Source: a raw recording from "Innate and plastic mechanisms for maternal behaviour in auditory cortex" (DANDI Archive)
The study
Pup-naive virgin female mice can learn to retrieve isolated pups while co-housed with a mother and litter. The authors imaged calcium in excitatory or inhibitory neurons of female auditory cortex during pure tones, pup calls and tempo-morphed calls, to ask how much cortical sensitivity to pup calls is innate and how experience and oxytocin shape it.

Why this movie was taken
It is one of many recordings, not chosen for what it shows, and may be uneventful. Mouse EV44 (C57BL/6) is a pup-experienced, co-housed virgin; left auditory cortex was imaged in vivo by two-photon microscopy. A calcium indicator (name not recorded) in inhibitory neurons brightens as calcium rises with firing. Pup calls with changed inter-syllable intervals were played; the session label includes 61f, listed as a prototypical call. Sound times are not stored, so changes cannot be tied to a call. One grey panel; 230 frames, about 0.256 s apart, 0 to 58.62 s, from raw frames 335-568 of 2020. Centred 5-frame running mean (1.3 s) blurs fast onsets; 1.1 px smoothing; fixed contrast, gamma 0.85; enlarged 1.5-fold. Fine flickering grain is photon noise. No motion or bleaching correction; scale not recorded; the picture may be rotated or mirrored.

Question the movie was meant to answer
Does the fluorescence of individual inhibitory neurons change while morphed pup calls are played, and if so in which cells, when, and together or separately?

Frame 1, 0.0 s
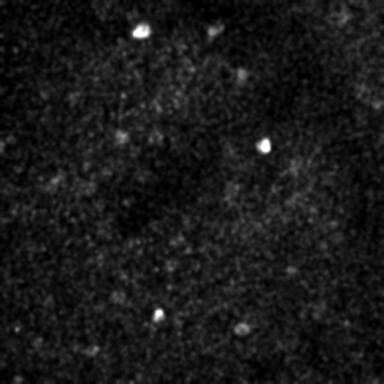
Inhibitory neurons of the left auditory cortex are at work here in a living mouse, and only they carry the calcium indicator, so the labelled somata lie scattered and far apart among unlabelled, mostly excitatory neurons. In cortex generally, sound drives excitatory cells and interneurons together; the interneurons release GABA, which limits how strongly and how long their neighbours fire and so sharpens responses to call timing. Firing opens voltage-gated calcium channels, and the indicator reports the resulting rise. This female has lived with a mother and litter, and the experiment asks whether altered syllable spacing changes which of her inhibitory cells respond.

At this moment three compact somata far outshine the rest, while several others are only modestly above background, one of them showing a faint ring with a dimmer centre, as expected when indicator stays out of the nucleus. A single frame cannot separate high calcium from heavy expression or an indicator-filled, unhealthy cell; only later change will. The diffuse haze between somata is probably out-of-focus dendrites and axons, and the darker patch in the middle of the field may be tissue shadowed by an overlying blood vessel. No cell can yet be called sound-responsive.

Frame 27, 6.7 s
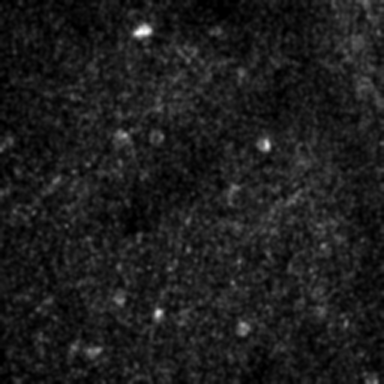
The brightest interneurons are losing calcium on different schedules, probably because each fired before or around the start of the movie and is now quieter while pumps and buffers clear the calcium. The small soma at the lower middle fades first, to about a third of its peak near 3.3 s, and recovers most of the way by about 5.5 s, which suggests renewed firing. The soma right of the dark patch stays bright until about 2.3 s, then loses more than half its signal by 5.4 s. The uppermost soma dips, rebounds and dips again near 5.9 s, and its fainter neighbour fades. Fixed heavy expression cannot explain these changes. The lower-right soma stays roughly steady, so a uniform loss of signal is unlikely.

At the end the neuropil itself brightens. From about 5.9 s the haze between the somata rises, most strongly in the hazy corner and in the tissue beyond the right-hand cell, gaining roughly a quarter to a third by 6.7 s. Because only inhibitory neurons carry the indicator, this haze is mainly their out-of-focus dendrites and axons, and in visual cortex such neuropil signals respond more reliably than the somata beside them (PMC5519560). A brief shared input, possibly a call, would produce this, but one event cannot be assigned to a sound.

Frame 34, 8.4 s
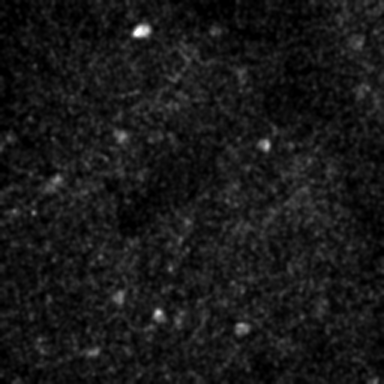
The neuropil wave is ending while two interneurons peak just behind it, as expected if shared excitation is followed by cell firing and calcium clearance. The haze falls back to its resting level by about 8.4 s. The uppermost soma roughly doubles from its dip near 5.9 s to a peak near 7.4 s, and the left neighbour of the ring-shaped soma peaks near 7.9 s; both are declining at the end. Fine neurites below the uppermost soma are clearer over the same second, and since they lead toward it, some may be its dendrites filling with calcium.

The response is selective. The soma right of the dark patch goes on dimming slowly, and the lower-middle and lower-right somata hold roughly steady. The apparent redrawing of faint cells such as the ring is no larger than photon noise allows, and the tissue shows no clear shift, so a change of depth is not needed to explain the main changes, although a small one cannot be excluded.

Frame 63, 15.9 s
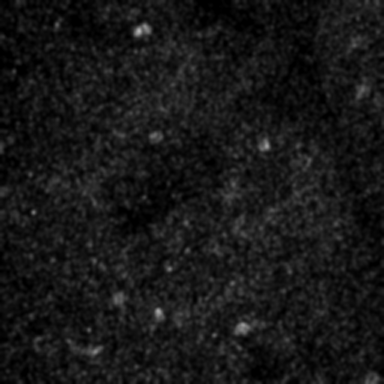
The interneuron right of the dark patch gives a clear candidate calcium event: it brightens from about 9.7 s, roughly doubles to a peak near 11.5 s, and is back near its starting level by 14.6 s, while the lower-right soma stays nearly steady. A burst of firing followed by slow calcium clearance would explain this. The uppermost interneuron dips at 9.5 s, peaks at the same time, then falls to about a third of that peak by 15.9 s; the left neighbour of the ring-shaped cell shows a small rise and then fades almost away. The lower-middle soma does not clearly join and slowly weakens.

Two bright cells therefore rise and fall together, without the strong neuropil wave seen at 6.7 s, so this looks like a locally shared, perhaps spontaneous, input rather than a repeat of that event. The uppermost soma looks two-lobed only as it dims; at high signal its display is saturated, and dimming can unmask a darker nucleus, so this shape change is not evidence of a new depth.

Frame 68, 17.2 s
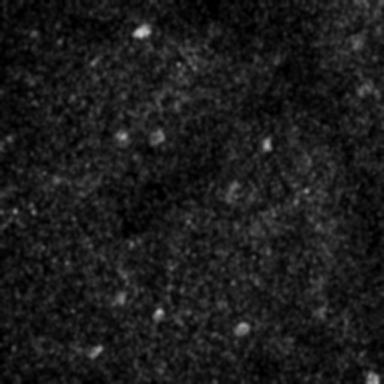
The inhibitory network gives a second neuropil wave. The haze climbs from about 15.9 s to a peak near 16.9 s, strongest again in the hazy corner and in the tissue beyond the right-hand cell, and begins to fall by 17.2 s. It comes about 10.2 s after the wave at 6.7 s and has nearly the same spatial pattern, so the same input may have returned, possibly the next call.

Several somata begin to rise with it: the uppermost cell from its dimmest level so far, the left neighbour of the ring-shaped cell, the ring-shaped cell itself and, most steeply, a soma cut off by the edge of the field. Neurites below the uppermost soma gain as well, as dendrites sharing the calcium rise would. The cell right of the dark patch, the lower-middle cell and the lower-right cell change little, so the response is shared by many processes but by only some cell bodies. The gains are not balanced by losses elsewhere, which argues against a simple change of depth.

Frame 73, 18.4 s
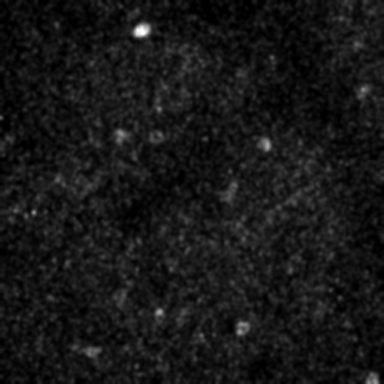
The neuropil wave has passed, and the somata are at different points of their own calcium responses. The haze is back to its resting level by 18.4 s. The edge-cut soma and the ring-shaped cell peak first, near 17.4 s, and are already falling. The uppermost interneuron more than doubles from its low near 16.4 s, mainly between 16.9 and 17.7 s, and is still near its peak at 18.4 s; the left neighbour of the ring-shaped cell peaks near 18 s and has just begun to decline. The neurites beneath the uppermost cell lose their signal sooner than the soma does, as thin processes with little volume commonly do.

The cell right of the dark patch, the lower-middle cell and the lower-right cell show no matching rise. The lower-right soma now looks like a ring, as indicator-poor nuclei make cells look, but in this photon noise a switch between ring and filled disc cannot be read as a change of section.

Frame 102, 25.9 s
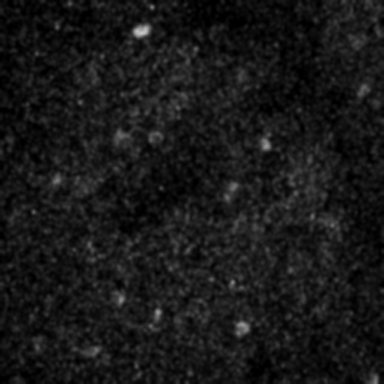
Two groups of interneurons now seem to take turns. The uppermost cell stays bright until about 20 s, falls to its lowest near 21.8 s and more than doubles again by about 24.3 s. The left neighbour of the ring-shaped cell, the faint soma near the hazy corner and the fine neurites fall and recover with it, so shared input to these cells, with calcium rising in soma and dendrites together, is the simplest reading. In contrast, the cell right of the dark patch and the lower-middle cell rise modestly near 20.5 s, and the uppermost cell's faint neighbour near 21.5 s, as the uppermost cell is falling.

The recovery at 24 s comes with little change in the strongest neuropil regions, so it differs from the waves at 6.7 and 16.9 s and is probably spontaneous. The soma just left of the lower-middle cell follows neither group closely: it roughly doubles by 21.5 s, dips near 23 s, rises again near 24.3 s and declines by 25.9 s. Separate firing is plausible there.

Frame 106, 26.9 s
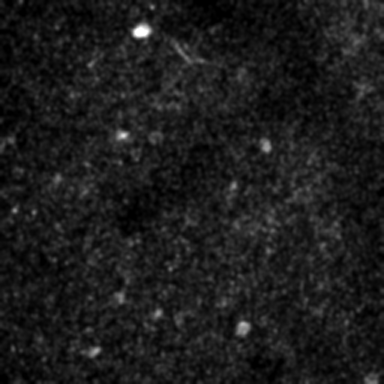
A third neuropil wave arrives, about 10.2 s after the second. The haze begins to rise near 26.1 s and is close to its peak by 26.9 s, again strongest in the hazy corner and beyond the right-hand cell. Three waves at an even interval fit repeated sound presentations better than chance movement, although no sound times are stored to confirm this.

The uppermost interneuron nearly doubles within a second, and the left neighbour of the ring-shaped cell gains almost as steeply, its core turning bright. A straight neurite and its branch below the uppermost soma stand out with them; it lies on a line leading toward that soma and is probably one of its dendrites, loaded with calcium at the same time. The lower-right cell also brightens, peaking near 26.6 s, which it did not do in the earlier waves. The ring-shaped, lower-middle and right-hand cells do not clearly join. The response is therefore shared but selective, and its members differ from one wave to the next.

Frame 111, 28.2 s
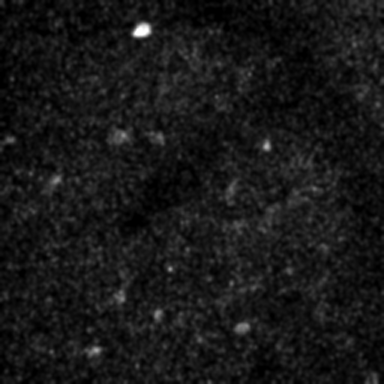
The third neuropil wave peaks near 27.1 s and has gone by 28.2 s, and calcium leaves the different compartments at different rates. The straight neurite and its branch below the uppermost soma fade almost completely within about a second, while the uppermost soma itself peaks near 27.9 s and stays bright. Thin dendrites clear calcium faster than a large soma, so this order fits one response decaying through a single cell, if the neurite belongs to it. Display saturation hides the uppermost soma's full range.

The left neighbour of the ring-shaped cell peaks near 27.4 s and then loses its bright core, leaving the broad dim profile it shows at rest. The lower-right soma also falls back from its brief rise. The ring-shaped cell gains a little near 28 s, and the right-hand cell stays dim, so neither follows the main group.

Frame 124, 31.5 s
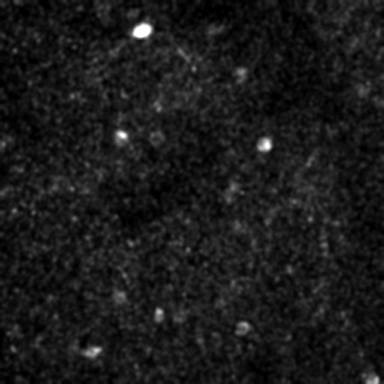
Several interneurons brighten together here, probably a spontaneous shared burst. The cell right of the dark patch is at its dimmest near 29.2 s, starts to gain at about 30 s and nearly triples by 31.5 s. The left neighbour of the ring-shaped cell roughly doubles over the same period, the uppermost cell recovers from its dip near 29.4 s, and the faint soma near the hazy corner, the uppermost cell's faint neighbour and the edge-cut soma also rise. The neurites below the uppermost soma brighten with them. The 1.3 s averaging hides which cell leads.

The neuropil regions that carried the three earlier waves barely change, and this burst comes about four seconds after the last of them, off their regular beat. It therefore appears to be driven from within the network or by the animal's state, not by the same input. The lower-right soma dims slightly and the ring-shaped cell drifts down, so the burst is broad but not field-wide.

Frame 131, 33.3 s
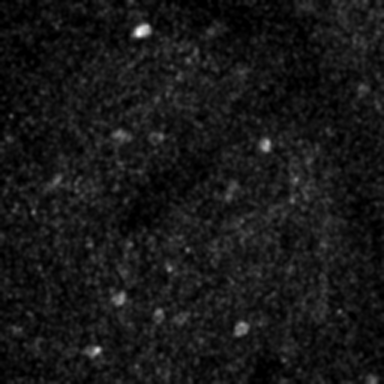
The shared burst is ending, and its members lose calcium together. They hold high until about 32.3 s. The left neighbour of the ring-shaped cell then drops by more than a third by 33.0 s and is left with its broad, dim resting profile. The cell right of the dark patch, the uppermost cell, the faint soma near the hazy corner, the edge-cut soma and the oblique neurite all decline over the same second. Cells that rose together and now fall together fit the end of a common bout of firing followed by calcium clearance.

The soma left of the lower-middle cell goes the other way and strengthens, and the lower-right soma rises slightly. Cells that were outside the burst can be active on their own schedule, so these small gains do not require a change of depth. The neuropil regions that carry the regular waves remain near rest.

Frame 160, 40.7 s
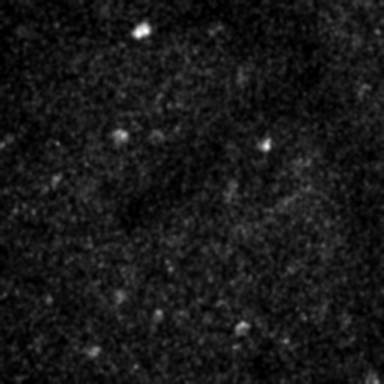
The network shows two kinds of event here, slow bursts in a group of interneurons and another neuropil wave between them. The uppermost cell, the left neighbour of the ring-shaped cell and the neurites rise together to about 35.3 s, fall to a trough near 37 to 37.6 s and recover to a second peak near 39.7 s, where the faint soma near the hazy corner also brightens. Because they share the cycle while the lower-right soma stays outside it, common input to a subset of cells is the simplest explanation. By 40.7 s these cells are fading again.

The fourth neuropil wave peaks near 37.4 s, again about 10.2 s after the one before, just when the group is dimmest. The uppermost cell does not brighten with it and peaks only some two seconds later, so the regular input and this group's rhythm are at least partly independent. The interneuron right of the dark patch peaks early, near 34.6 s, is lowest near 37 s, gains only a little at 39.7 s and brightens at 40.7 s as the others fade, which suggests separate drive.

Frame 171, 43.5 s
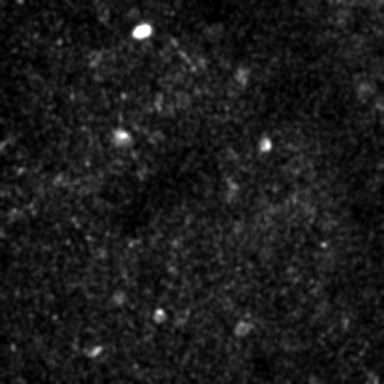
A new shared burst is building in the interneurons. The left neighbour of the ring-shaped cell gains steadily and is about half again as bright by 43.5 s; the uppermost cell rises from its dip near 41 s by a similar proportion. The lower-middle soma, which took little part in the cycles since the start, joins after about 42.5 s, and the faint soma near the hazy corner roughly doubles. The cell right of the dark patch has also risen since 40.7 s and holds a raised level.

The processes follow the somata. The fine vertical process above the left neighbour emerges by about 42.0 s, and the oblique neurite toward the uppermost cell by 43.0 s, as dendrites sharing a calcium rise would. The soma left of the lower-middle cell and the lower-right soma do not rise, so the burst is shared by a subset and is not field-wide.

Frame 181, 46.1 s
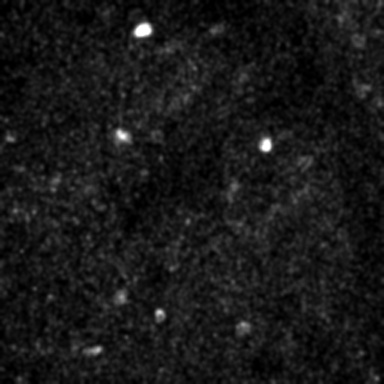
This is the strongest shared burst of the movie so far. The cell right of the dark patch gains steadily from 43.5 s to a peak near 45.3 s, when the left neighbour of the ring-shaped cell, the lower-middle soma and the uppermost cell's faint neighbour peak as well. The uppermost cell is at its brightest near 44.5 s, where saturation flattens its display, and the faint soma near the hazy corner leads, near 43.8 s. By 46.1 s the lower-middle soma has lost almost half its signal and the left neighbour about a third, while the right-hand cell is still bright. Shared input followed by different rates of calcium clearance would produce this order.

The oblique neurite brightens with the early part of the burst and is almost gone by 46.1 s, as a thin dendrite that clears quickly would be. The neuropil rises only modestly, about seven seconds after the fourth regular wave, so the burst falls off that beat and is probably spontaneous. The lower-right soma does not join, so the burst is not field-wide.

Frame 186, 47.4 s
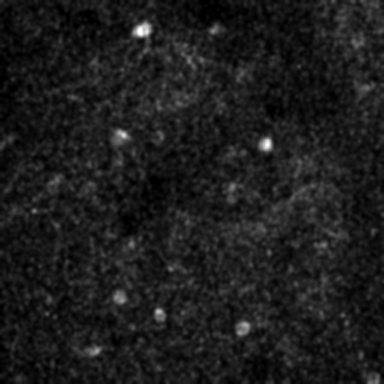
The shared burst decays and a fifth neuropil wave begins on top of it. The left neighbour of the ring-shaped cell loses its bright core between 46.1 and 46.8 s, the uppermost cell dims to a local low near 47.4 s, and the right-hand cell, which held its calcium longest, fades more slowly. The lower-middle soma stays at the lower level it had reached.

The haze then climbs from about 46.3 s and is close to its peak at 47.4 s, about 10 s after the wave at 37.4 s, in the same two regions. A neurite emerges below the uppermost soma by 47.1 s, the lower-right soma brightens strongly after its low at 46.3 s, and the soma left of the lower-middle cell and the uppermost cell's faint neighbour also gain. The left neighbour begins to recover. Cells outside the earlier burst thus rise with this wave while burst cells are still clearing calcium, and that mixture produces the opposite changes without needing a shift in depth.

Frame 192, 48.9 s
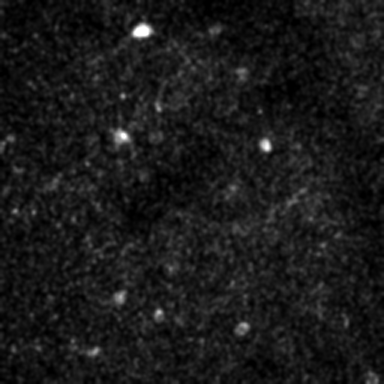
The fifth neuropil wave peaks near 47.6 s and subsides, and the uppermost cell and the left neighbour of the ring-shaped cell rise just behind it. The left neighbour gains by more than half to a peak near 48.4 s, and short processes, probably dendrites, radiate from its soma and show it to be multipolar. Soma and processes brighten together, as expected if firing raises calcium throughout the cell. The uppermost cell climbs from its low at 47.4 s to a peak near 48.9 s, its flanking processes brightening with it. A curved neurite above the ring-shaped cell also becomes clear.

The soma at the edge of the field peaks near 47.9 s, and the lower-right soma, which rose with the wave, is already falling. The cell right of the dark patch and the ring-shaped cell stay nearly level. As after the waves at 6.7, 16.9 and 27.1 s, the haze leads and these two somata follow within about a second, so a sound-driven response in them is plausible, though they also brighten between waves.

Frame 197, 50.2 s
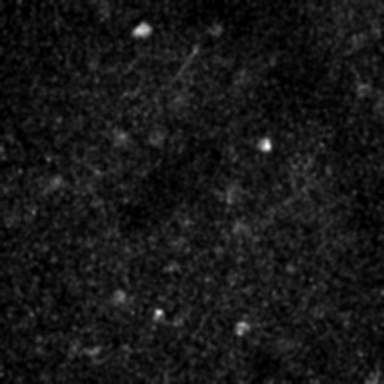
The interneurons that followed the fifth wave are now clearing their calcium. The left neighbour of the ring-shaped cell falls to about a quarter of its peak by 50.2 s, and its short processes vanish with it. The uppermost soma loses half its signal over the same time, its dendrites and the faint soma near the hazy corner fade, and the haze is at rest. Cells and processes that rose together are declining together, as the end of a shared bout of firing would produce.

The cell right of the dark patch holds its level, so it is outside this decline. The lower-middle interneuron brightens modestly from about 49.7 s, which could be separate firing. A straight process appears briefly below the uppermost soma near 50.2 s; it slopes the opposite way to the oblique neurite of the earlier bursts, so it is a different process, and its owner cannot be traced.

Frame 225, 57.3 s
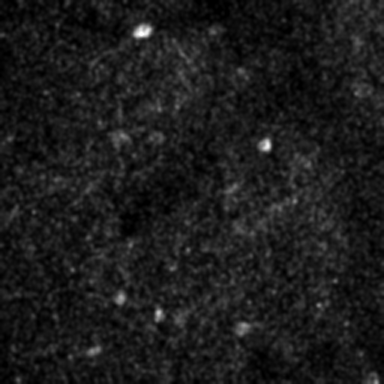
The bright group goes quiet and then partly recovers. The uppermost soma falls to its lowest of the movie near 52.5 s, more than doubles by 54.5 s and dips again near 56.6 s. The left neighbour of the ring-shaped cell and the oblique neurite are almost lost at the first low and recover only weakly, so this is a small burst. The cell right of the dark patch dims to about 52.2 s and recovers further, peaking near 55.6 s, later than the uppermost cell. The lower-middle interneuron is lowest near 53.5 s and recovers by 56.1 s, later still.

The lower-right soma does the opposite: it gains almost half to a peak near 52 s and falls to a low near 54.5 s, with a smaller rise in the ring-shaped cell. Both are outside the bright group, so separate firing while that group is silent is plausible, and inhibition between the two sets could contribute. At 57.3 s the haze begins to rise again, and neurites emerge below the uppermost soma and above the left neighbour.

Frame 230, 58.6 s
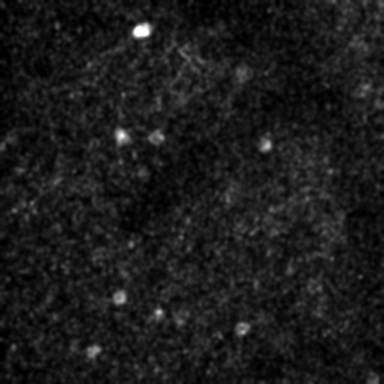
The sixth neuropil wave peaks near 57.9 s, again about 10.2 s after the one before, and an unusually large set of interneurons rises with it. The left neighbour of the ring-shaped cell more than triples into a bright core, the ring-shaped cell roughly doubles, and the uppermost cell gains by more than half. The soma left of the lower-middle cell, the process at the lower left and the faint soma near the hazy corner gain as well. The processes on both sides of the uppermost soma light up toward it, as dendrites of one active cell would. Soma and neighbour rise together here, so the earlier idea that the ring and its left neighbour merely exchange places in depth does not hold.

The cell right of the dark patch, the lower-middle soma and the uppermost cell's faint neighbour dim instead. They brightened together in the burst near 45 s, so they may form a second group that the regular input does not excite. The even spacing of the six waves makes the call schedule the likely driver, but without stored sound times this remains an inference.

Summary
Inhibitory neurons in this co-housed female's left auditory cortex carry the calcium indicator, so firing brightens their scattered somata and the haze of processes between them. In cortex generally, such cells release GABA, which limits and times their neighbours' responses to sound.

The neuropil brightens in six brief waves, at 6.7, 16.9, 27.1, 37.4, 47.6 and 57.9 s. Each gains about 20 to 30 percent in the most responsive regions, the hazy corner and the tissue beyond the right-hand cell, and lasts one to two seconds. The spacing is an even 10.2 s.

Somata add slower, partly shared bursts. The uppermost cell, the left neighbour of the ring-shaped cell, a faint soma near the hazy corner and nearby neurites rise and fall together every few seconds. The cell right of the dark patch, the lower-middle cell and the uppermost cell's faint neighbour share fewer, larger events, at the start and near 45 s. Both groups join in the biggest burst, near 44 to 45 s.

Depth movement is not needed to explain this. Fine structure outside the active cells stays the same throughout, sideways shift is tiny, and the gains in the bursts have almost no matching losses. Somata change little with a few microns of axial motion (PMC7318612). A small contribution cannot be excluded without a calcium-insensitive label.

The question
Yes, fluorescence of individual inhibitory neurons changes, both together and separately. The neuropil waves are probably responses to the calls: they keep one interval, and another recording of this mouse, with prototypical calls, shows field-wide waves at the same interval. Sound times are not stored, so this is inferred, and no wave can be matched to a particular morph.

The best candidates for sound-driven cells are the uppermost cell and the left neighbour, which rise during or within about a second or so of five of the six waves. They are dim at the fourth, and they also rise between waves. The ring-shaped cell joins at 17 and 58 s, and the lower-right cell at 27 and 48 s. The cell right of the dark patch shows clear events (0 to 2, 11.5, 31.7 and 45.3 s) but not on the regular beat. The 1.3 s averaging hides fast onsets.

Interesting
1. The neuropil answers on every beat, whereas each soma answers only on some. In visual cortex, too, neuropil is more reliable than neighbouring somata (PMC5519560). Processes of many inhibitory cells may pool a dependable call signal. Confidence is moderate to high for the regular waves and moderate for calls as the cause. Aligning the full recording to logged call times, with silent trials, would test this.

2. Two groups of interneurons share bursts but differ in timing, and only one tends to follow the waves. They could be different subtypes, since in visual cortex interneuron subtypes differ in their coupling to network activity (PMC6557841). Confidence is moderate for the groups and low for subtype. Subtype labelling and longer recordings would test this.

3. Processes leading to the uppermost cell, and those radiating from the left neighbour, brighten with their somata, and the neurite near the uppermost cell fades sooner. This suggests dendritic calcium entry during firing. Confidence is moderate for shared calcium and low for which process belongs to which cell. A depth stack and faster imaging would test this.

